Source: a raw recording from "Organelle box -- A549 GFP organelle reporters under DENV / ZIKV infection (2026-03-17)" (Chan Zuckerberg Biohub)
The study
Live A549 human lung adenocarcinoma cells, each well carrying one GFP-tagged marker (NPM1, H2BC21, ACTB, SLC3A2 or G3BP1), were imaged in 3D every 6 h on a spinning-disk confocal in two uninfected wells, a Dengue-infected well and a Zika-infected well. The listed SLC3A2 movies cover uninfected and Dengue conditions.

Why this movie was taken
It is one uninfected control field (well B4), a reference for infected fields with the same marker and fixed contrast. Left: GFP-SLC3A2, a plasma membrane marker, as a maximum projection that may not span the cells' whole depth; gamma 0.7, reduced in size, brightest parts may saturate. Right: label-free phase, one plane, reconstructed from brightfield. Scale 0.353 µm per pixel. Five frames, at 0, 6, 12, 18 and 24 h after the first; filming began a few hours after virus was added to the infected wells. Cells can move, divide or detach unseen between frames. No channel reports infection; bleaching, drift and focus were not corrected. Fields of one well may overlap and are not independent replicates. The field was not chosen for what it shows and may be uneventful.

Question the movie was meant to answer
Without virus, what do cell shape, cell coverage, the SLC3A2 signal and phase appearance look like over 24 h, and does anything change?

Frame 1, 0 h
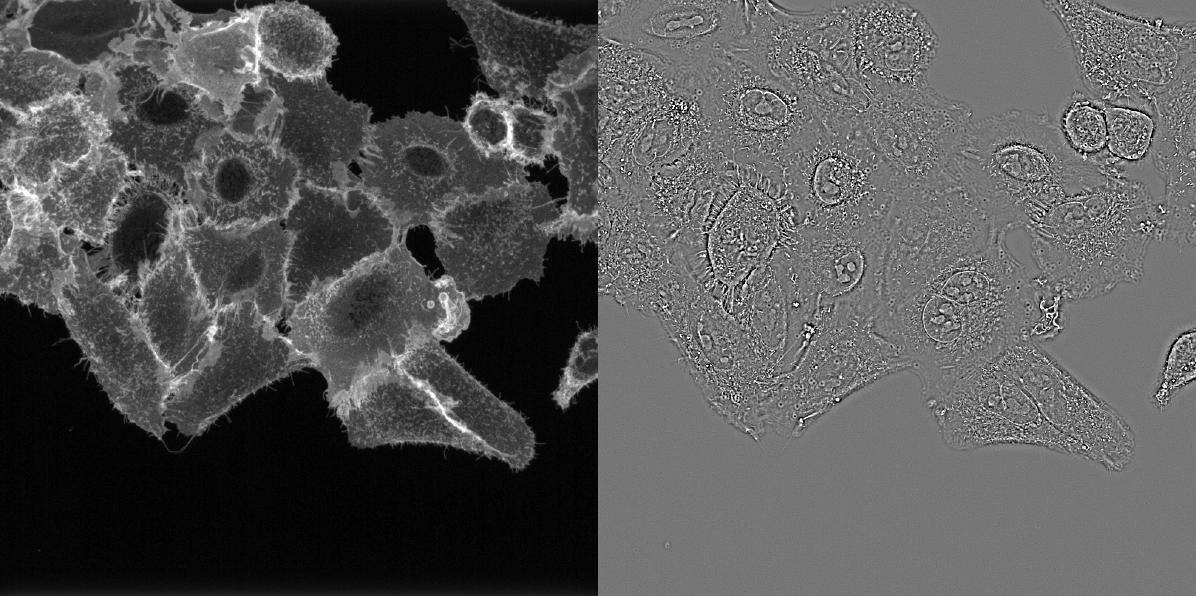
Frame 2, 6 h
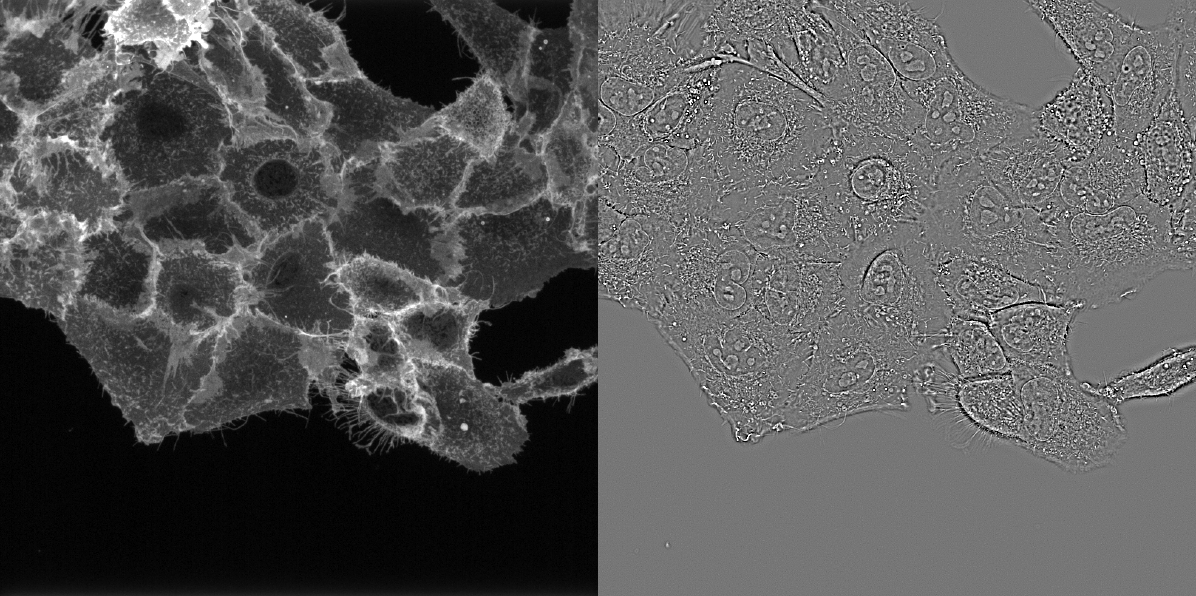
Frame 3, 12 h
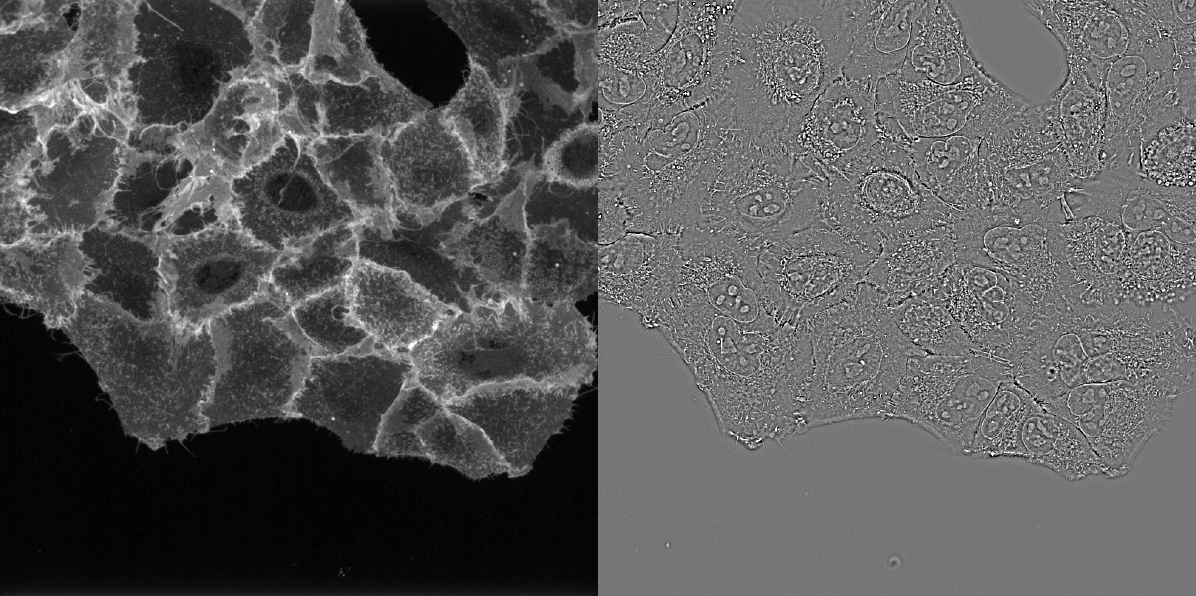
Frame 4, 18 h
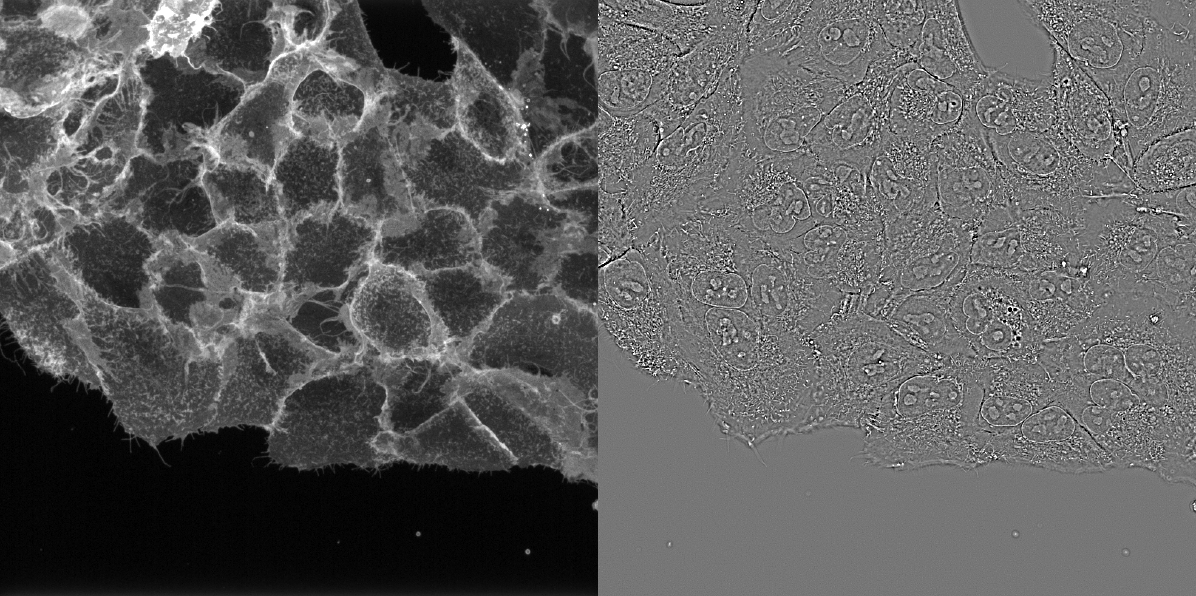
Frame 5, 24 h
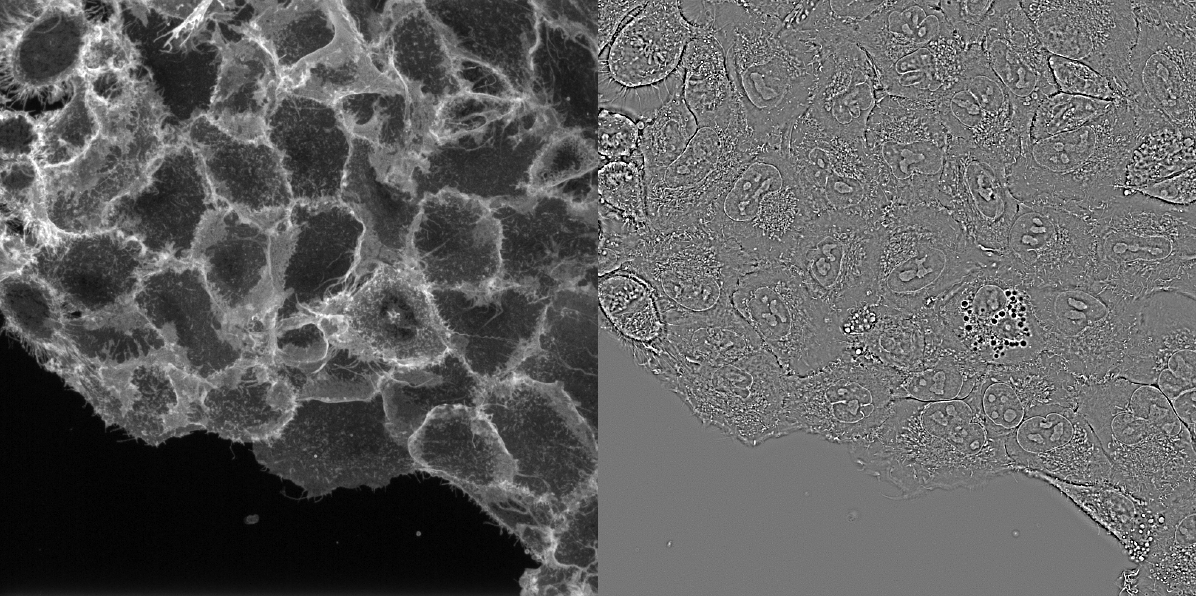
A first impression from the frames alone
Rapid build-up of large round inclusions in one uninfected, probably multinucleate cell. Phase shows no obvious inclusions at 12 h, a few dark round ones beside the nuclei at 18 h, and dozens packed around them at 24 h. The cell keeps its nuclei and its place among neighbours, so this is not plain lysis. Lack of matching SLC3A2 rings argues against vacuoles whose membrane is rich in this marker, but not against endolysosomal, ER or macropinocytic vacuoles that have lost it, nor against lipid droplets seen out of focus. The same cell's multinucleate state suggests, as a guess, a stressed, polyploid or senescent cell. It matters because such vacuolation could be scored as a viral effect in infected fields.

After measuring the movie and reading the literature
Round bubbles fill one uninfected lung cancer cell
In a culture without virus, one lung cancer cell with a lobed and a round nucleus went from a few to a few dozen small round inclusions between two images six hours apart; what they contain, and why they formed, could not be tested.

The deciding tests, a through-focus look at the raw stack and dyes for lipid, acid compartments and fluid uptake, cannot be run here. What is seen is one uninfected cell that fills with small round inclusions late in the movie. None is detected at its position at 12 h; a few lie beside the nuclei at 18 h and a few dozen surround them at 24 h. A shape-filtered count gives 0, 0, 0, 3 and 22 over five frames, with cores of about 1.0-1.7 µm. The cell stays spread and keeps a lobed and a round nuclear profile. The 18 to 24 h link is reasonable; the 12 to 18 h link depends on nuclear shape and place, as template matching failed there.

Could processing have produced it? A general focus change could not: fine texture is steady from 12 to 24 h. But the phase panel is one plane of a reconstruction, clipped at black, so a local shift of focus in a domed cell could change the sign or visibility of bodies already present. Six hours between frames hides the true speed. The GFP panel is a maximum projection that may miss the top of the dome; only rings of about 15 grey levels or more would have been noticed, so lack of SLC3A2 rings is weak evidence.

The contents remain uncertain. The inclusions are as deeply dark as a neighbour's droplets are bright, with equally sharp edges, and a related reconstruction keeps dense nucleoli positive through focus. That slightly favours fluid-filled vacuoles. Against it, six bright bodies are detected in the same cell and two dark ones in the bright neighbour, a dengue-field cluster mixes both signs, and droplet-rich cells in an uninfected field show bright rims and dark spots over the nucleus. Lipid bodies off their best plane are nearly as likely.

Comparable cells appear in 2 of 5 other movies, one uninfected and one in the dengue well, where infection of the cell is unknown. A rise to dozens is seen in 1 of 4 uninfected movies. The multinucleate link is untested: 2 of 3 clear cells look multinucleate, 1 does not, and many lobed cells have none by eye. Senescence and stress were not examined.

The record does not mention it. The nearest paper opened already describes spontaneous vacuolization in cultured cells; only this single-cell example is new. It does show, from at most two uninfected cells, that such inclusions alone need not mean infection.

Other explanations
1. Lipid droplets or lamellar bodies off their best plane: about 40%. For: the mixed-sign bodies above; in DENV_0 a cluster dark at 6-12 h is mixed at 18-24 h, though I did not verify that it is the same cell throughout; in u1_8 rim droplets are bright while spots over the domed cell's nucleus are dark; one inclusion overlies a nucleus in the main cell. Against: sharp edges and deep contrast beside an in-focus nuclear envelope.
2. Swollen ER or mitochondria in a dying cell: about 7%. For: fast onset. Against: the cell stays spread with its nuclei; no later frame shows its fate.
3. Wrong-cell linkage or debris on top: about 3%. Against: the inclusions surround the nuclei of one cell at 18 and 24 h.
Multinucleate, stressed or senescent cause: untested. Two of 3 clear cells look multinucleate and 1 does not; many lobed or multinucleate cells lack inclusions by eye, but I did not count them.

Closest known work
Nearest: PMC5342458 (opened, passages), a review stating that vacuolization in cultured animal cells can arise spontaneously or from viruses and chemicals. Same: spontaneous vacuoles. Left as new: only the 6-hourly label-free record of 1 uninfected A549 cell, content unproven.
PMC7948989 (opened, passages): senescence-associated, dextran-filled macropinocytic vacuoles in U2OS. Differs: drug or LY6D induced.
PMC11599563 (opened, passages): LAMP-1-positive vacuoles over hours in hypotonic or low-chloride medium. Differs: culture-wide treatment.
PMC10014542 (opened, passages): vacuolization in A549 by MscL expression. Differs: forced channel expression.
PMC7431134 (opened, passages): phase sign through focus; method only.
PMC6922317 (opened, passages): refractive-index imaging of lipid droplets; bears on rival 1.
PMC6199859 (abstract only): staurosporine-induced polyploid giant A549 cells.

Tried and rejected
First blob detector had a sign error in its intensity test, which made its counts useless; replaced in checks. GFP template matching failed at 12-18 h and was weak at 18-24 h. The u1_4 18 h dark cluster is irregular debris. A general focus change was rejected by steady texture contrast, but a local one was not. Searches for DENV/ZIKV vacuolization, refractive index of vacuoles, spontaneous A549 vacuolation, multinucleate senescent A549 vacuoles and A549 droplets or lamellar bodies gave no report of this event in the abstracts seen.

